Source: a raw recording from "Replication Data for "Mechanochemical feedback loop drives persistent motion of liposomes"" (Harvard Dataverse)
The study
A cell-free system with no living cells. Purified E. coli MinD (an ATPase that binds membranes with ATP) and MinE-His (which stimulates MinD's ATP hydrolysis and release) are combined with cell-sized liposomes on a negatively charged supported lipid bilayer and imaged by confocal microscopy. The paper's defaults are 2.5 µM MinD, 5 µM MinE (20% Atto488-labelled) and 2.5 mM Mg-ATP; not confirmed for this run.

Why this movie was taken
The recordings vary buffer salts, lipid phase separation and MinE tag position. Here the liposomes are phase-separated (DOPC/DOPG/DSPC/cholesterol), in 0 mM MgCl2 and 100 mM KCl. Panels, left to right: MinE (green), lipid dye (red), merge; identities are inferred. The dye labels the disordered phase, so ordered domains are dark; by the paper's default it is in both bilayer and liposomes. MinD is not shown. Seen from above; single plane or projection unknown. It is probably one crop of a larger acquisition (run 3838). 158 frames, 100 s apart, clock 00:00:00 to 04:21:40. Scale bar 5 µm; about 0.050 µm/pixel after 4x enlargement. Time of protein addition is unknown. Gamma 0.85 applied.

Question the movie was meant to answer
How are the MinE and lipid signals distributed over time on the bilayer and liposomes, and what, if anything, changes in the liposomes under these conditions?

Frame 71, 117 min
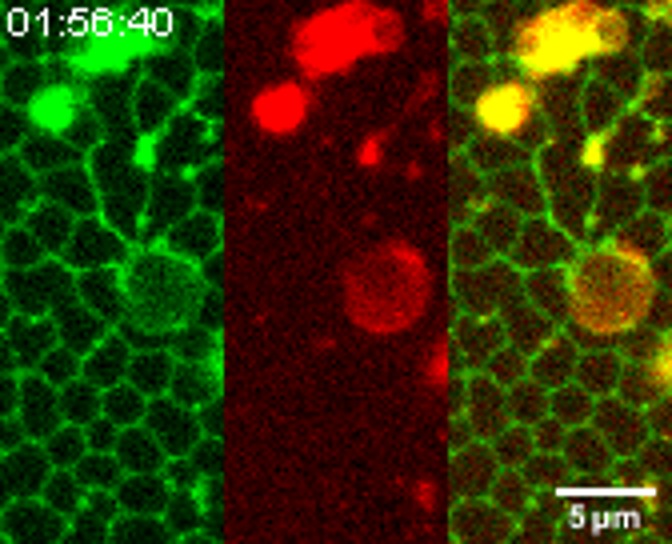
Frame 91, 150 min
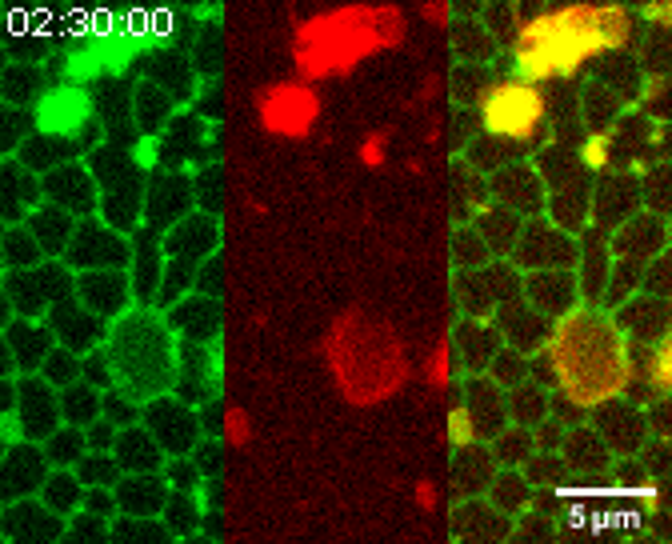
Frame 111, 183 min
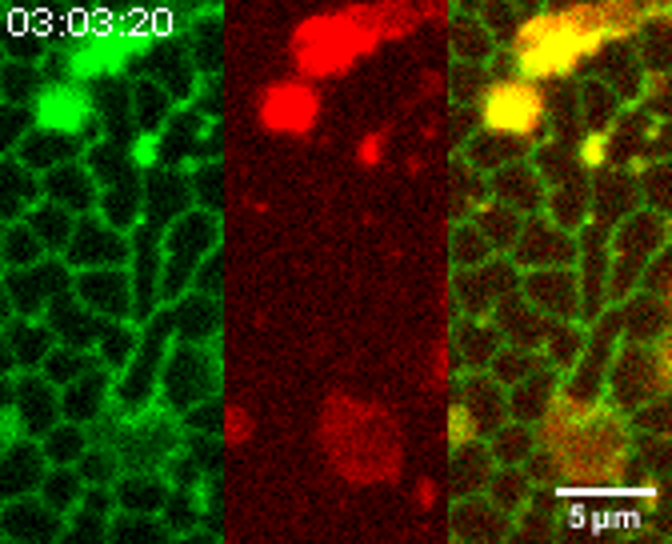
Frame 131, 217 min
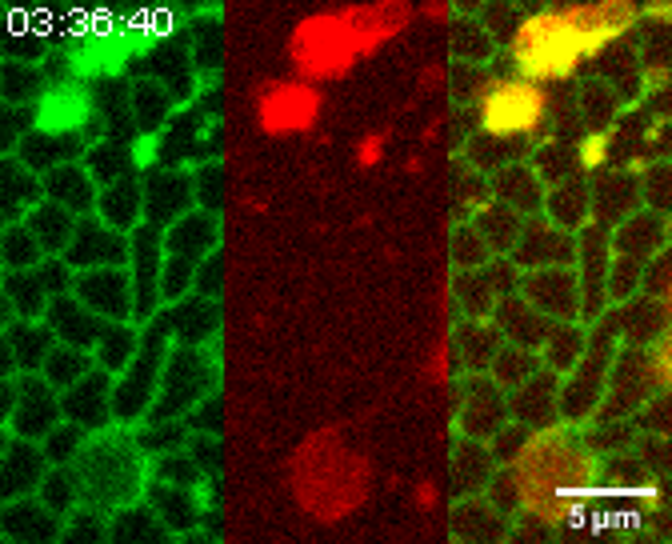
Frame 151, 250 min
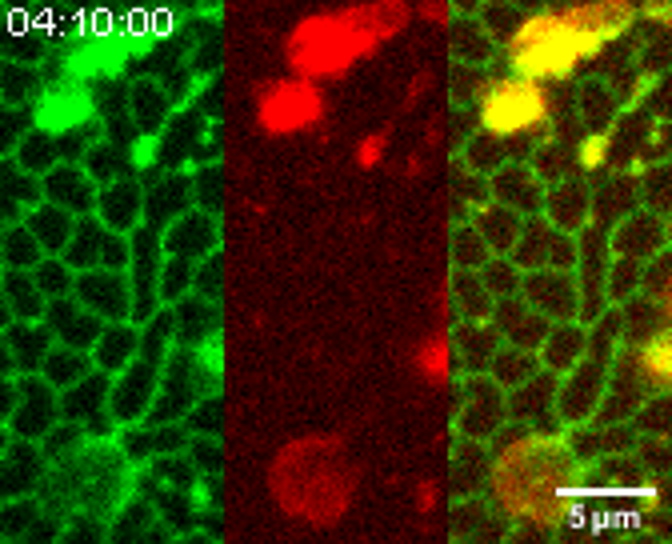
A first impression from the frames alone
The moving liposome writes its path into the Min pattern as paired MinE strands that persist for over an hour. Seen: strands a few µm long flank MinE-poor lanes about 1 to 1.5 µm wide. They are laid down in segments and have no clear dye counterpart. The oldest straight lane stays open to the last frame, while the younger lane is later cut by new borders. Inference: MinE borders attached to the vesicle's rear are drawn out and then hold their place, so the pattern stores the vesicle's history and relaxes by adding borders rather than by shifting them. It is unknown whether the stored track could steer a later vesicle.

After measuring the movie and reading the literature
Moving liposomes leave a few stretched pattern cells
A creeping lipid vesicle wipes out the honeycomb protein pattern beneath it and leaves a few stretched cells on its path for over an hour, but most cells that form behind it look ordinary, the untouched pattern nearby is just as frozen, and lipid left behind may help form some of the lines.

Several tests went against the first reading. The stretched cells are few: in the main movie 1 or 2 of 10-17 swept cells late in the run, and a within-frame test does not separate swept from unswept ground (p = 0.50 and 0.89), partly because little unswept ground is left. The track is no more durable than its surroundings: from frame 66, 91-98% of borders in swept and 94-99% in never-swept ground are still in place after 50 minutes. And of five lanes in this acquisition only one is clearly uncut at the end.

What remains is this. MinE outlines a honeycomb on the bilayer. A liposome about 4.9 µm wide crosses it, 14 µm in about two hours. Cross-borders present before it arrives are gone after it passes, and a dark lane flanked by two MinE strands opens at its rear. The two main lanes lie within about half a micrometre of the tracked path. The strands of lane 1 stay in place to within a pixel from frame 90 to 150. No fully unswept cell in the sampled frames was that long, though one partly swept cell just passed the cutoff. A similar lane follows one liposome in each of two sister crops, so three liposomes but a single run; neither crop of the 150 mM KCl run shows paired strands.

The lipid question is open. With the same measure on every border, the main strands carry no more dye than many others, so my earlier sign of enrichment there is withdrawn. But one strand in 3838-1 and one in 3838-7 outrank nearly all other borders (1 of 11 and 0 of 6 as high), and in 3739-3 a single strand carries lipid and MinD where ordinary borders are MinD-poor. Lipid left by the vesicle probably contributes to some strands; it does not obviously explain both strands of a pair.

Could processing make this? The lanes are visible in single frames, so averaging did not create them. Averages of 6-8 frames (10-13 min) do hide faster changes, the authors' crops were chosen around single liposomes, the plane is unknown, and gamma and clipping make contrasts relative. A focus dip near frame 132 lowers retention briefly.

My reading is a vesicle that redraws a mesh which is otherwise frozen. Quasi-stationary MinDE meshes are known (PMC6803595); the local redrawing by a moving vesicle is what I did not find in print. Pulling by the rear, and chemical maintenance of the track, are inferences. The source paper could not be read.

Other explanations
1. Lipid tether or residue is the main scaffold (about 25%; about 65% that it contributes to some strands). For: 3838-1 left strand, median lipid contrast 11.7, with 1 of 11 other borders as high, and a visible thread; 3838-7 left strand 10.3, 0 of 6 as high. In 3739-3 one strand has lipid 7.5 ± 1.2 vs 2.2 ± 0.3 and MinD +9.6 ± 2.9 vs -2.6 ± 1.0 at equal MinE contrast (102 vs 99), against simple bleed-through (one strand, and strand and border estimators differ). Other swept borders also tend to carry more lipid than unswept ones: 4.3 vs 2.5, 3.9 vs 0.7, 6.9 vs 2.5 in three crops (n 12/11, 7/4, 4/2; not significance-tested; swept borders are also slightly brighter in MinE). Against: main strands do not exceed other borders, and partner strands (3.5, 3.1) are ordinary. A tube too thin for the dye is not excluded.
2. Scratch or fixed bilayer defect (about 2%): the same ground earlier held ordinary cells and cross-borders.
3. Chance long cells or general mesh coarsening (about 8%): only 1-2 stretched cells at a time, and the within-frame Fisher tests are negative. Against: repeated placement directly behind the liposome in three crops.
4. Track-specific memory: not supported. Steering of a later vesicle is untestable in these crops.

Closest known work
Nearest: PMC6803595 (opened), a review reporting from Glock et al. 2019 (original not opened) that MinDE forms spots, mesh and labyrinths, quasi-stationary once established while proteins keep exchanging, with more than one pattern coexisting. Same: the frozen mesh. Left as new: a moving liposome locally erases and redraws mesh cells.
PMC6922632 (opened, passages): quasi-stationary patterns whose outcome depends on starting conditions; no liposome.
PMC7986748 (opened, passages): MinDE deforms flat vesicles and tubes on supported bilayers; no path left in a mesh.
PMC9214524 (opened, passages): droplets leave chemical trails that act as memory on other droplets; trail is in bulk, unstructured, and affects movers, which is not tested here.

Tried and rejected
First tracker thresholds found nothing; retuned. 3838-1 and 3838-7 tracks covered only 34 and 22 frames, so path overlay was done only in the main movie. Claim that stretched cells are statistically enriched within a frame: not supported. Claim that the main lane 2 left strand is unusually lipid-rich: withdrawn after the matched estimator. Track-specific persistence: rejected. My earlier statement that the 3838-1 lane stays open to the end: corrected. FRAP, perturbation and vesicle-steering tests cannot be run on these files.

